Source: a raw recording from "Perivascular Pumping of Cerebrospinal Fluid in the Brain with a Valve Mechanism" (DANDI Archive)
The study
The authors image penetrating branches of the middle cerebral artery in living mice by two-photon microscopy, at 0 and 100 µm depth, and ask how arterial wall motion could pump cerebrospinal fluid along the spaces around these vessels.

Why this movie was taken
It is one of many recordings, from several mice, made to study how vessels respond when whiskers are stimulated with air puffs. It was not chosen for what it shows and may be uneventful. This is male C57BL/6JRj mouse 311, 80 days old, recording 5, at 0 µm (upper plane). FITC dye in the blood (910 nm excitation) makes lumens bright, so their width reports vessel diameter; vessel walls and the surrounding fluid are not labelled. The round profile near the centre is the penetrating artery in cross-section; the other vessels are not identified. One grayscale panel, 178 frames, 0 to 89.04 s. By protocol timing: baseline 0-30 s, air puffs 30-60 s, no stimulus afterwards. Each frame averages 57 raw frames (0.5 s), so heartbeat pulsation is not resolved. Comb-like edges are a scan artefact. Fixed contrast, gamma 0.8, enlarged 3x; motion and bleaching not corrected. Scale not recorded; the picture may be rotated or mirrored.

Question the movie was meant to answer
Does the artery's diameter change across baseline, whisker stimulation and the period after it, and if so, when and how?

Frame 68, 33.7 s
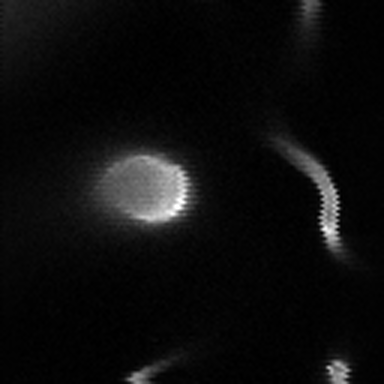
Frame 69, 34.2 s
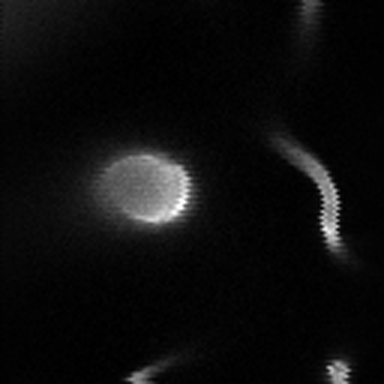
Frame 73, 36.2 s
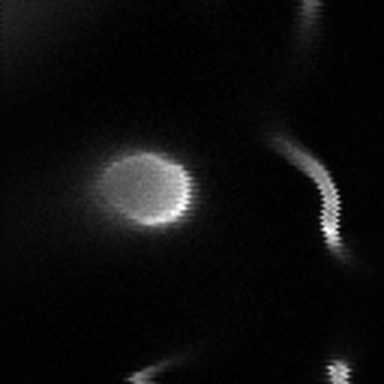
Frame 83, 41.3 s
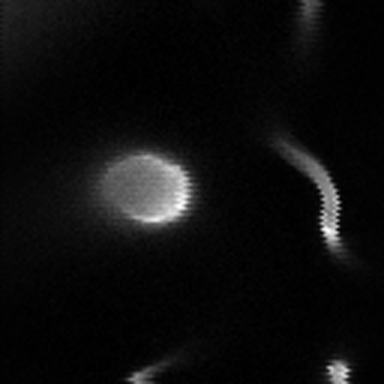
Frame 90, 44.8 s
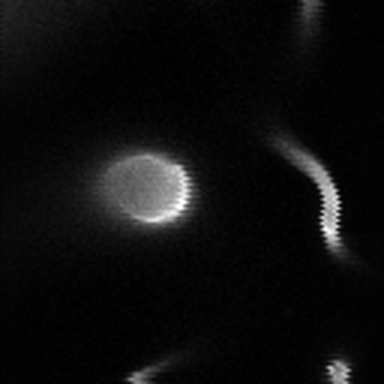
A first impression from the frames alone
A small edge vessel goes dim before the artery dilates and stays mostly dim until the artery has nearly recovered. Seen: this profile is mostly bright in the baseline frames, with brief dips near 8-10 and 15 s. It dims from about 31.7 s, up to 1.5 s before the artery moves, and looks dimmer, often with dark gaps inside it, in nearly all sampled frames from 32.7 to about 68 s. The exception is a flare near 63.9 s. It is bright again from about 71.9 s to the end. The notes rejected the initial dimming because similar dips occurred at rest, but that does not explain its persistence for some 35-40 s. Known: red cells exclude the plasma dye, so a higher red-cell share darkens a lumen, and red-cell flow can rise during functional hyperaemia. Inference: red-cell supply in this vessel may rise for the whole stimulated period, starting before the local artery widens. The main rival is a small sustained tissue shift at puff onset that moves this clipped vessel in depth or partly out of the field.

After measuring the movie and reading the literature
Capillary dims at puffs, but also at rest
In one recording a tiny vessel beside a brain artery went mostly dim for about 40 seconds, starting about 2 seconds before the artery widened, but in a second recording of the same vessel an equally large drop came at rest, so a link to whisker stimulation is not shown and the cause (probably more red cells) is inferred.

The main limits come first. The puff-time dimming is one event. The only repeat of the same capillary did not show it, no recording without puffs was available, and red cells could not be counted. What follows is about one capillary in one mouse, with a second capillary as company.

Plasma carries the dye and red cells exclude it, so a cell-rich lumen looks dimmer (established knowledge). In recording 5 the small vessel at the lower edge is bright and steady from about 17 to 31 s, falls between 31.2 and 32.7 s, and is dim in most frames until about 71 s. The artery begins to widen at 33.7 s. The first reader's description holds, with extra flares and two very dark frames at 50.8-51.3 s.

The change is local. At the step the edge vessel falls to 0.68 and a lower-left capillary to 0.73, while artery interior, other vessels and background stay within about 3%. The lumen gains a dark core and brighter rim. No sideways shift is visible at that moment, but brightness does correlate with shift over the whole trace (r 0.56), half-maximum edges move a little, and depth was not measured. A larger red-cell share is the likeliest cause and remains inferred.

The link to stimulation is not shown. Of four large early drops across the two recordings, three precede any puff, and the one in recording 1 is as large as the puff-time one. Recording 1 was already dim at puff onset, so it shows that puffs are not needed without excluding that they can help. No region among 15 in four other movies steps down by more than 7% at onset; one swings widely at rest and brightens at onset. Speaking for a puff effect, the longest dim run, 19.1 s, lies in the puff period, against 8.0 s or less at rest, and occupancy beats circular shifts in recording 5 (0.006, window chosen afterwards); in recording 1 it does not (0.39).

Averaging 57 raw frames cannot by itself create a level change lasting tens of seconds, but it hides single cells and limits timing to 0.5 s. Fixed contrast clips 14% of bright lumen pixels, which shrinks the drop and flattens the bright state. The field edge cuts the vessel, so a depth movement is not wholly excluded.

The nearest opened paper, PMC8270975, already reports variable capillary responses to whisker stimulation; PMC10495839 reports spontaneous stalls that lessen around dilation. Left as new is only a long-lived two-level brightness in one capillary. The source paper could not be opened.

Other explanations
1) Puff-evoked rise in red-cell supply before local dilation (about 30%). For: timing, the lower-left capillary dimming within about 1 s, and long persistence in 1 trial. Against: 3 of the 4 early drops precede puffs; in rec 1 three dilations come without matching dimming (edge-diameter r -0.21, against -0.60 in rec 5); 0 of 15 regions elsewhere.
2) Tissue shift or focus change (about 10%). For: vessel clipped by the field edge; whole-trace correlation with x shift 0.56; centroid moves about 1 enlarged px with the artery; half-maximum boundary changes. Against: no visible shift at 31.7 s, stable neighbours, dark core, and similar drops at rest with a still artery. Axial shift not measured.
3) Bleaching, laser power or scaling (<2%): neighbours are flat and the vessel re-brightens.
4) Bright plateau is a plasma-filled stall and dimming is flow restarting (about 25%, overlaps the explanation kept): cannot be separated at 0.5 s averaging.
5) Dim state is a packed-cell stall (about 10%): dim epochs fluctuate and are far less dark than the roughly 9 s stall-like event in rec_16006617, where the lumen falls to about 0.05. The 50.8-51.3 s pair could be a brief plug.
Percentages overlap; they are judgements.

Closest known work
Nearest opened: PMC8270975, whisker stimulation with two-photon capillary measurements: red-cell velocity rises, onsets vary between vascular arbors, and responses are often small beside ~0.1 Hz baseline fluctuation. Same stimulus and vessel class; it averages trials of velocity, whereas here one vessel's brightness has two levels. PMC10495839 (opened): spontaneous capillary stalls, mostly under 8 s, fewer around arterial dilation, declining before peak diameter; stalls there are stationary shadows, not tested here. PMC12340613 (opened): spontaneous, sometimes repeated stalls with local hypoxia. PMC6750893 (opened): unequal, fluctuating red-cell partition at branches, a possible cause. PMC11369082 (opened): capillary velocity responses to whisker stimulation. PMC7571285 and PMC5114676: abstracts only. PMC6501506: could not be opened. What is left as new is only the description of long (up to about 19 s unbroken) two-level brightness in one capillary across two recordings, slowly co-varying with a neighbour.

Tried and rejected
Bleaching, power and scaling. Lateral shift as the cause of the step itself. Generality: 0 of 15 other regions. Locked switching of the two capillaries: not supported in rec 5. Packed-cell stall for the whole dim epoch. Not run: red-cell counting, no-puff control, axial shift, a formal bimodality test, and a chance estimate for a drop falling within 2 s of puff onset.

